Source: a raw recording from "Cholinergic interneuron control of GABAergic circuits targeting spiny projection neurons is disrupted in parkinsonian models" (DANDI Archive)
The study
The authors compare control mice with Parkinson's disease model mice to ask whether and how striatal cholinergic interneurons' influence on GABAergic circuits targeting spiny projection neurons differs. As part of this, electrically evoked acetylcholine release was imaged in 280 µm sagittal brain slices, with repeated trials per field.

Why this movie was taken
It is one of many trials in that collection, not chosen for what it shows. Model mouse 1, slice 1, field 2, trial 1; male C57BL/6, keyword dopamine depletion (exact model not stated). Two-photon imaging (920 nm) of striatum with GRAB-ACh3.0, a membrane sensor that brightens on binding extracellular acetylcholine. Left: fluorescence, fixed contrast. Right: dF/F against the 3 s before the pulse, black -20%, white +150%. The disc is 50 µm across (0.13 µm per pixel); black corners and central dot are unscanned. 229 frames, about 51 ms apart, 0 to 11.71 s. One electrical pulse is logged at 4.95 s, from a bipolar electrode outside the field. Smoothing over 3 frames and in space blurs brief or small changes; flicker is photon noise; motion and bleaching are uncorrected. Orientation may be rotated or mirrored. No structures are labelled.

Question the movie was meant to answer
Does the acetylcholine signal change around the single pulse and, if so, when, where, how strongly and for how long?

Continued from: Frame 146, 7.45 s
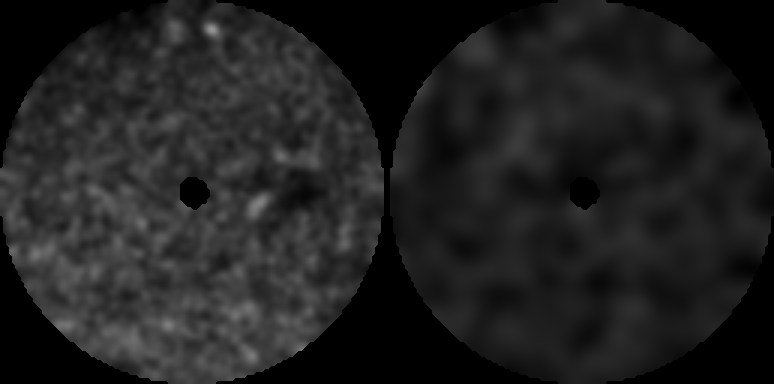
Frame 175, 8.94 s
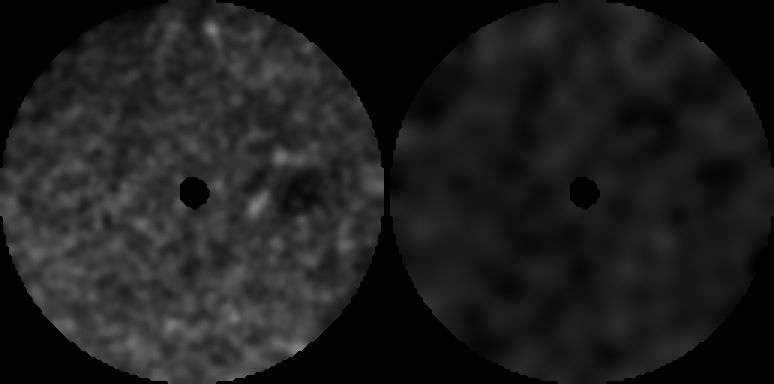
The striatal neuropil stays near its resting acetylcholine signal from about 2.5 to 4 s after the pulse, with no renewed synchronous release. GRAB-ACh3.0 dF/F flickers near zero. A darker patch near the centre at 7.70 s is gone by the next sampled moment and a faint brighter one at 8.22 s does not persist or spread, so neither is a local pause or release event.

The field then slips to about 3 to 4% below the pre-pulse baseline, most of it between 8.6 and 8.9 s. A cholinergic pause is unlikely, since in other striatal slices it begins directly after the evoked spikes and lasts well under a second after a single spike (PMC12187130). The step is also too abrupt for smooth bleaching alone. Late dips of this size occur in other recordings of this set, control mice included, so a small instability of baseline is the likeliest reading, although a slight fall in resting tone cannot be excluded.

Ongoing interneuron firing, if present, is probably again balanced by acetylcholinesterase. The sensor-poor patch and its bright borders hold their places, so tissue movement is unlikely to be hiding a late response.

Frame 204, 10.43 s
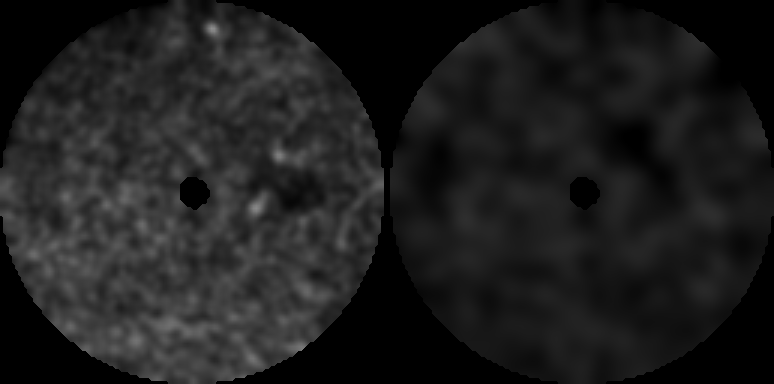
The striatal neuropil stays at rest from about 4 to 5.5 s after the pulse, with no renewed synchronous acetylcholine release. GRAB-ACh3.0 dF/F flickers around a mean that remains 2 to 4% below the pre-pulse baseline; it is no darker at 10.43 s than at 8.94 s. The small decline is thus real in the signal but has levelled off, which fits steady bleaching poorly. Slow baseline drift is a likelier reading than falling tone.

One faint patch at 9.91 s, peaking near +20%, overlies the short bright process beside the sensor-poor patch, but it is gone by 10.17 s. It exceeds what that site showed before the pulse, yet it lasts no longer than the three-frame smoothing, and chance patches as large appeared elsewhere at rest. Because this process barely responded to the evoked release, noise or a slight focus shift on a bright structure is a better explanation than local release. A dark patch near the centre at 10.43 s is equally isolated.

Cholinergic firing, if it continues, is probably too asynchronous, or its acetylcholine too quickly hydrolysed, to register. A single pulse thus leaves no clear lasting change in acetylcholine here.

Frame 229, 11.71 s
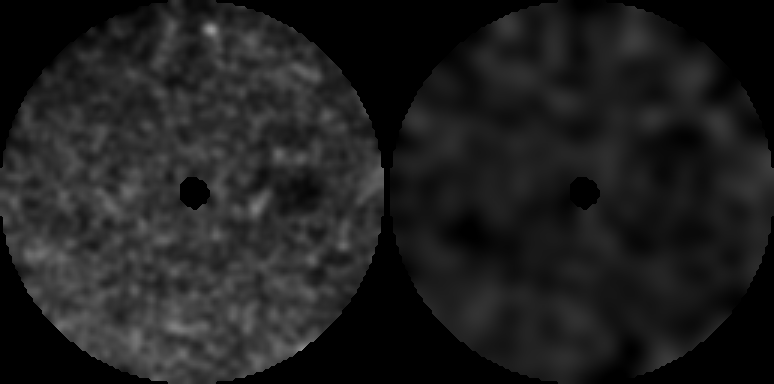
The striatal neuropil stays at its resting acetylcholine signal to the end of the recording, almost 7 s after the pulse, with no late release event. GRAB-ACh3.0 dF/F flickers near zero in patches that change place every quarter second, and the small late deficit has largely recovered by about 11.4 s, which argues against progressive bleaching as its cause. The coarser mottling at 11.71 s is probably noise, since the last frame has fewer neighbours to average. The sensor-poor patch and its bright borders hold their places.

In this trial, then, one pulse evoked one field-wide response, which rose within about 80 ms to a smoothed mean near +135%, halved in roughly a quarter of a second and was nearly gone by about 1.3 s, leaving a few percent that faded by 1.8 s. This fits a brief, synchronous burst from overlapping cholinergic axons, followed by hydrolysis, diffusion and sensor unbinding.

The trial cannot show whether the pulse drove those axons directly or through other inputs, nor whether dopamine depletion changed the response; those need drugs and control mice.

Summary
Striatal acetylcholine comes mainly from cholinergic interneurons with overlapping axons. Release raises it, acetylcholinesterase and diffusion lower it, and GRAB-ACh3.0 reports the balance with its own delay. From 0 to 4.83 s the neuropil stayed at rest, showing only noise-like flicker on a slow drift from about +4% to -1%. The response began around the pulse logged at 4.95 s. The smoothed signal rose first centrally at 4.88 s, reached about +80 to +110% there at 4.93 s, and filled the field by 5.03 s at a mean near +135%. Frame averaging and scan timing probably explain both the apparent early start and the centre-first pattern, which also opens responses in other recordings of the set, control mice included. Centre and rim then fell together, halving in about a quarter of a second, to roughly +70 to +85% at 5.24 s and +5 to +20% at 5.70 s. A residue of about 3% lasted to 6.7 s. The signal then stayed within about 4% of baseline to 11.71 s, without a second release event. This fits a brief, synchronous burst of release followed by hydrolysis, diffusion and sensor unbinding.

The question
Yes, the acetylcholine signal changes, and the movie answers this clearly for timing, extent and smoothed size. It rises at the pulse (4.88 to 4.98 s), covers essentially all the neuropil by 5.03 s, and peaks there at a field mean of about +135%, read from the unclipped fluorescence; local peaks are higher, and smoothing still blurs the exact onset and height. Frames from 5.14 to 5.70 s show a field-wide decay with a time constant of about 0.28 s. The main response ends about 1.3 s after the pulse. The quiet frames before 4.83 s and after 6.7 s make chance flicker an implausible explanation. One trial cannot show reliability, the effect of dopamine depletion, or action on GABAergic circuits.

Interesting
1. Some bright structures respond weakly. The rim spot lies over a bright punctum and rises only about 15%, and the central weak zone centres on the bright process beside the dark patch, which rises about 30%; the dark patch itself rises nearly as much in relative terms as the field. The same places respond weakly in another trial of this field. Internal sensor or autofluorescence probably dilutes dF/F there, with less responsive surface sensor. Sure of the place, unsure of the cause. Test with saturating acetylcholine, an antagonist and sensor-free tissue.

2. Decay is similar across the field, about 0.25 to 0.31 s in every sector, and nearly identical in another trial of this field, but it ranges from about 0.22 to 0.38 s in recordings from other mice. Sensor unbinding alone is therefore unlikely to set it, and in other striatal slices acetylcholinesterase inhibition prolongs the signal (PMC13449880). Fairly sure of the pattern, unsure which step limits it. Test with graded acetylcholinesterase inhibition and sensor off-rates measured by rapid acetylcholine washout.

3. No broad undershoot directly follows the response. A cholinergic pause may be absent, or hidden by low resting tone and the sensor tail. The field dips 2 to 4% from about 8.7 s and largely recovers by 11.4 s, too late for a pause and matched in size in control recordings, so probably baseline drift. Low confidence. Test with trial averaging, no-pulse controls, muscarinic antagonist to reveal tone, and simultaneous interneuron recordings.

